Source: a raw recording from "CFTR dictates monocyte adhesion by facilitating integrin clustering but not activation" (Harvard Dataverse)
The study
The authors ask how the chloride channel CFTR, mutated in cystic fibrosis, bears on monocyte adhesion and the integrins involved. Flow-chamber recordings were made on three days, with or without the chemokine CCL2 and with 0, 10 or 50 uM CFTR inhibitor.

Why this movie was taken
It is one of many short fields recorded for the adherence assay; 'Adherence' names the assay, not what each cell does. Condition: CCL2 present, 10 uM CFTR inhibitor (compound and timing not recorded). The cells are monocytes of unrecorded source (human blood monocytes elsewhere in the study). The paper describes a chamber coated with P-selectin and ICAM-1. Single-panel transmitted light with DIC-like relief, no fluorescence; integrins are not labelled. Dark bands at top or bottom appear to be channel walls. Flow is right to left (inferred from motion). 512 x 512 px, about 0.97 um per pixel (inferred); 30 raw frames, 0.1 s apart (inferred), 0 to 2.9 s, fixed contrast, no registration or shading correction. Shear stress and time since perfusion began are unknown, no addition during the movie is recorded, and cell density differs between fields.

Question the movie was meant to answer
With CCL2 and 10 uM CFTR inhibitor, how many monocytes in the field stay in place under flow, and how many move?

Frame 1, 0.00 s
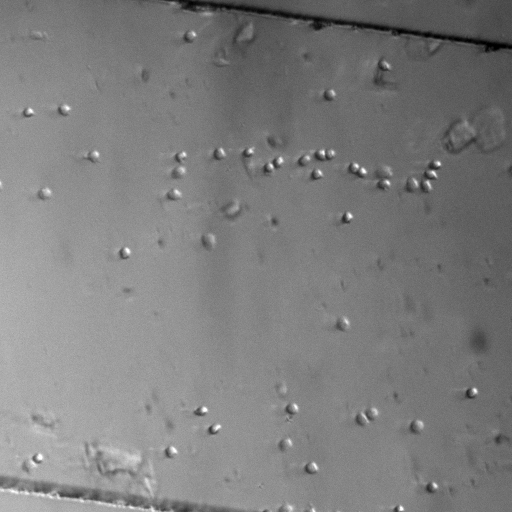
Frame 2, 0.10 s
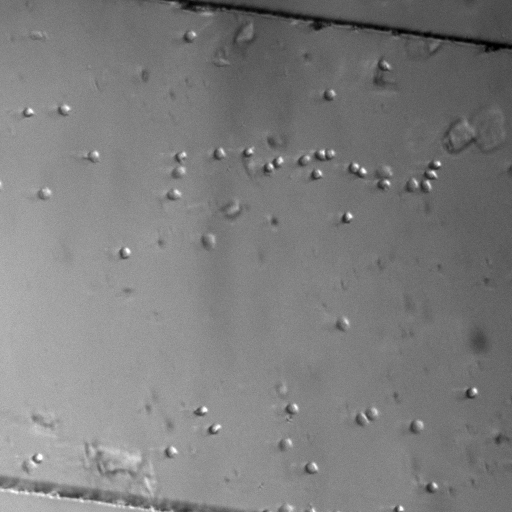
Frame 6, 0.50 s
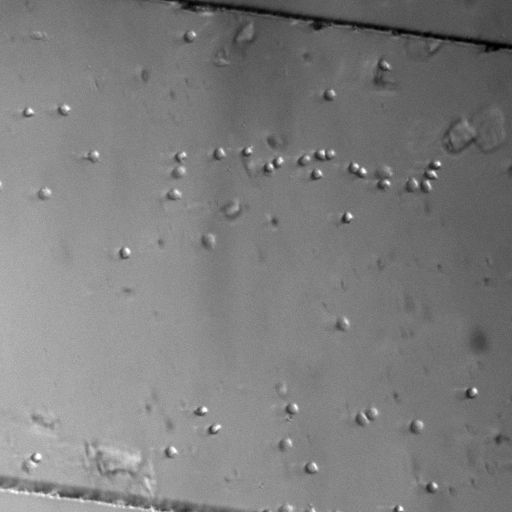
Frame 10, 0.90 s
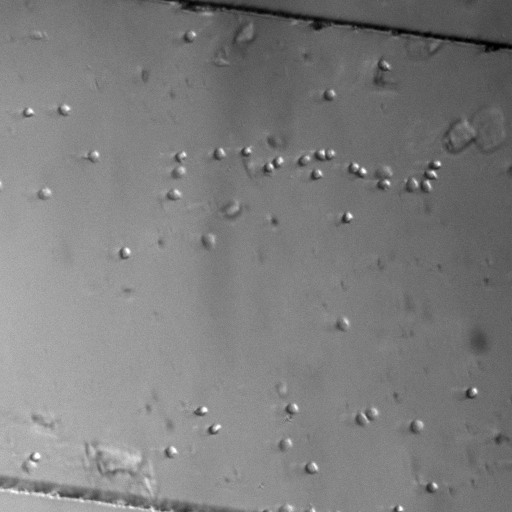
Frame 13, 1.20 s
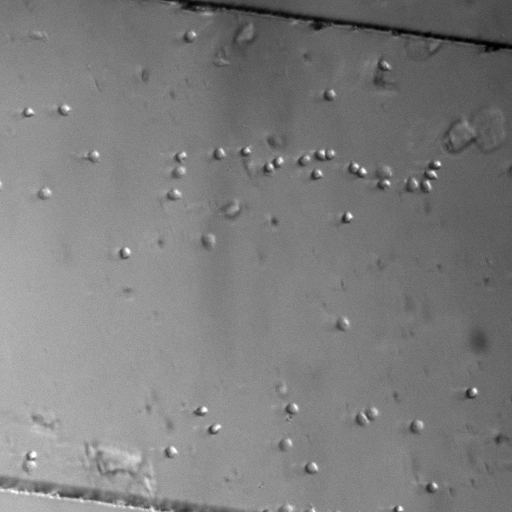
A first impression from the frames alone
No cell is carried through, so the movers could be loosely held or free cells in very slow flow. Seen: no free-stream monocyte crosses or enters the field in 2.9 s, and the fastest motion is about 12 um/s. Established: at shear commonly used in such assays, an unbound near-wall cell moves far faster than this. Inference: either cells are no longer being supplied and shear is substantial, making the movers true slow rollers, or the flow is nearly stopped and the movers are hardly bound. In the second case the held majority was barely tested and 'over 90% in place' would say little about integrin strength. Held neighbours and uneven mover speeds do not exclude this.

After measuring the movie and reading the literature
Fast cells do cross; blur hid them
The field looked as if no cell was carried through, but removing the still background shows at least three cell-sized objects racing past at millimetres per second as faint blurred lines, so the flow was not nearly stopped when they passed and the slow cells at the wall were most likely being held back.

What cannot be settled comes first: the height of the fast objects above the wall is unknown, and no unbound cell at the wall was seen in this movie, so wall shear is not measured.

The reader saw no monocyte carried through and worried that flow had nearly stopped, so that the slow cells might be free and the held majority barely tested. The premise is an effect of motion blur. Subtracting the still background reveals faint straight lines parallel to the channel. Seven pass a strict threshold, and six of these form three events that run on from one frame to the next along the same line (frames 2-3, 16-17, 28-29). In those rows, the other 28 frames are silent. In frame 28 one object covers about 390 px, at least 3.8 mm/s on the inferred scale. The same search at wrong angles found none. Adherent-cell images smeared into quiet frames were recovered up to about 3.8 mm/s and mostly lost at 6 mm/s, so counts are minima. Width and contrast fit a cell, though cell type cannot be told.

The movers were described correctly: the fastest of three averages 6.5 um/s and reaches about 13. Carried objects are about 300 times faster, a ratio free of inferred scale and frame rate. That meets the reader's own refutation test, apart from height. For channels 29-250 um high, the speed implies wall shear rates of at least about 520-60 per second, where an unbound cell at the wall should outrun the movers about tenfold or more (inference). One object near the side wall of a sister field moved 310-500 um/s. In a much taller channel, wall shear could still be weak.

Streaks occur in four of five other movies, with and without CCL2, with and without inhibitor. The fifth, without either, shows none at the strict threshold although injected cells at 1-2 mm/s were found there 10 of 10 times. So passing cells are common but not universal, and nothing here compares treatments.

The likeliest account is ordinary: flow is on, few cells remain suspended, and the slow cells are held back by the surface. That last step is inferred, and which bonds do it is untested. A neutrophil assay on a similar coating perfused, washed, then counted arrested cells in nine fields; a similar protocol would explain the sparse supply but is not documented here. The source paper could not be opened, and the record gives no shear. Measuring speed from blur length is established for monocytes. There is no new biology; the streaks may serve as flow tracers.

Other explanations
1. Flow nearly stopped, movers free (first reader's second branch). Against: 3 linked events near the start, middle and end of the movie at millimetres per second. About 2%. A pause between events is not excluded for the gaps, but the fastest mover advances steadily through them.
2. Streaks are sensor or processing artefacts. Against: wrong-angle controls 0; the tilt differs between movies; they start and stop mid-field and continue in the next frame; same rows silent in the other 28 frames. Under 1%.
3. Streaks are debris, platelets or red cells. Integrated contrast matches adherent cells, type unproven; they still act as tracers. About 20%.
4. Tall channel, weak wall shear. Not excluded, since H is unknown: several hundred um would give only tenths of a dyn/cm2. Then the held cells were tested weakly, and part of the reader's worry survives. About 10%.
5. No supply at all but substantial shear (first branch). The shear half is likely right; the no-supply half is wrong (at least 3 objects in 2.9 s).

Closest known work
Nearest: PMC5434452 (opened): human monocytes on collagen at 0.6 dyn/cm2, rolling about 27-30 um/s; speed taken as blur length over time. Same principle; there blurs come from the maximum over 120 frames of rollers, limited to about 112 um/s, not from free cells in one exposure. Nothing biological is left as new.
PMC5013657 (opened): human neutrophils on P-selectin/ICAM-1/IL-8, channel about 29 um high and 300 um wide, 6 dyn/cm2; perfused 10 min, washed 5 min, arrested cells counted in nine fields. Similar coating and count; such washing would leave few free cells, and mid-channel speed there would be about 4.4 mm/s (my calculation, 1 cP). Different cells; this channel is about 490 um wide, so only a lead.
PMC13685610 (opened): later monocyte study citing the CFTR work; the passages read give no flow-chamber shear.
PMC13065618 (opened): separates free-flowing from interacting neutrophils by velocity; different cells and purpose.

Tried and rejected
Could the processing create it? Median subtraction cannot make tilted streaks that continue between frames, and the wrong-angle search gave 0. The reverse holds: exposure averaging and fixed display contrast explain why stills show no crossing cell.
Generic blob search swamped by slow cells in other movies. First tracker locked to neighbours and crashed; replaced. Three low-contrast tracks in a check wandered without a consistent flow direction and are discarded. Some first guessed cell positions for contrast missed the cells; replaced by 47 detected blobs. First injection script failed. My first draft called field 9 uninformative; injection shows it can be searched, so its absence is now counted against generality. Absolute shear not claimed.

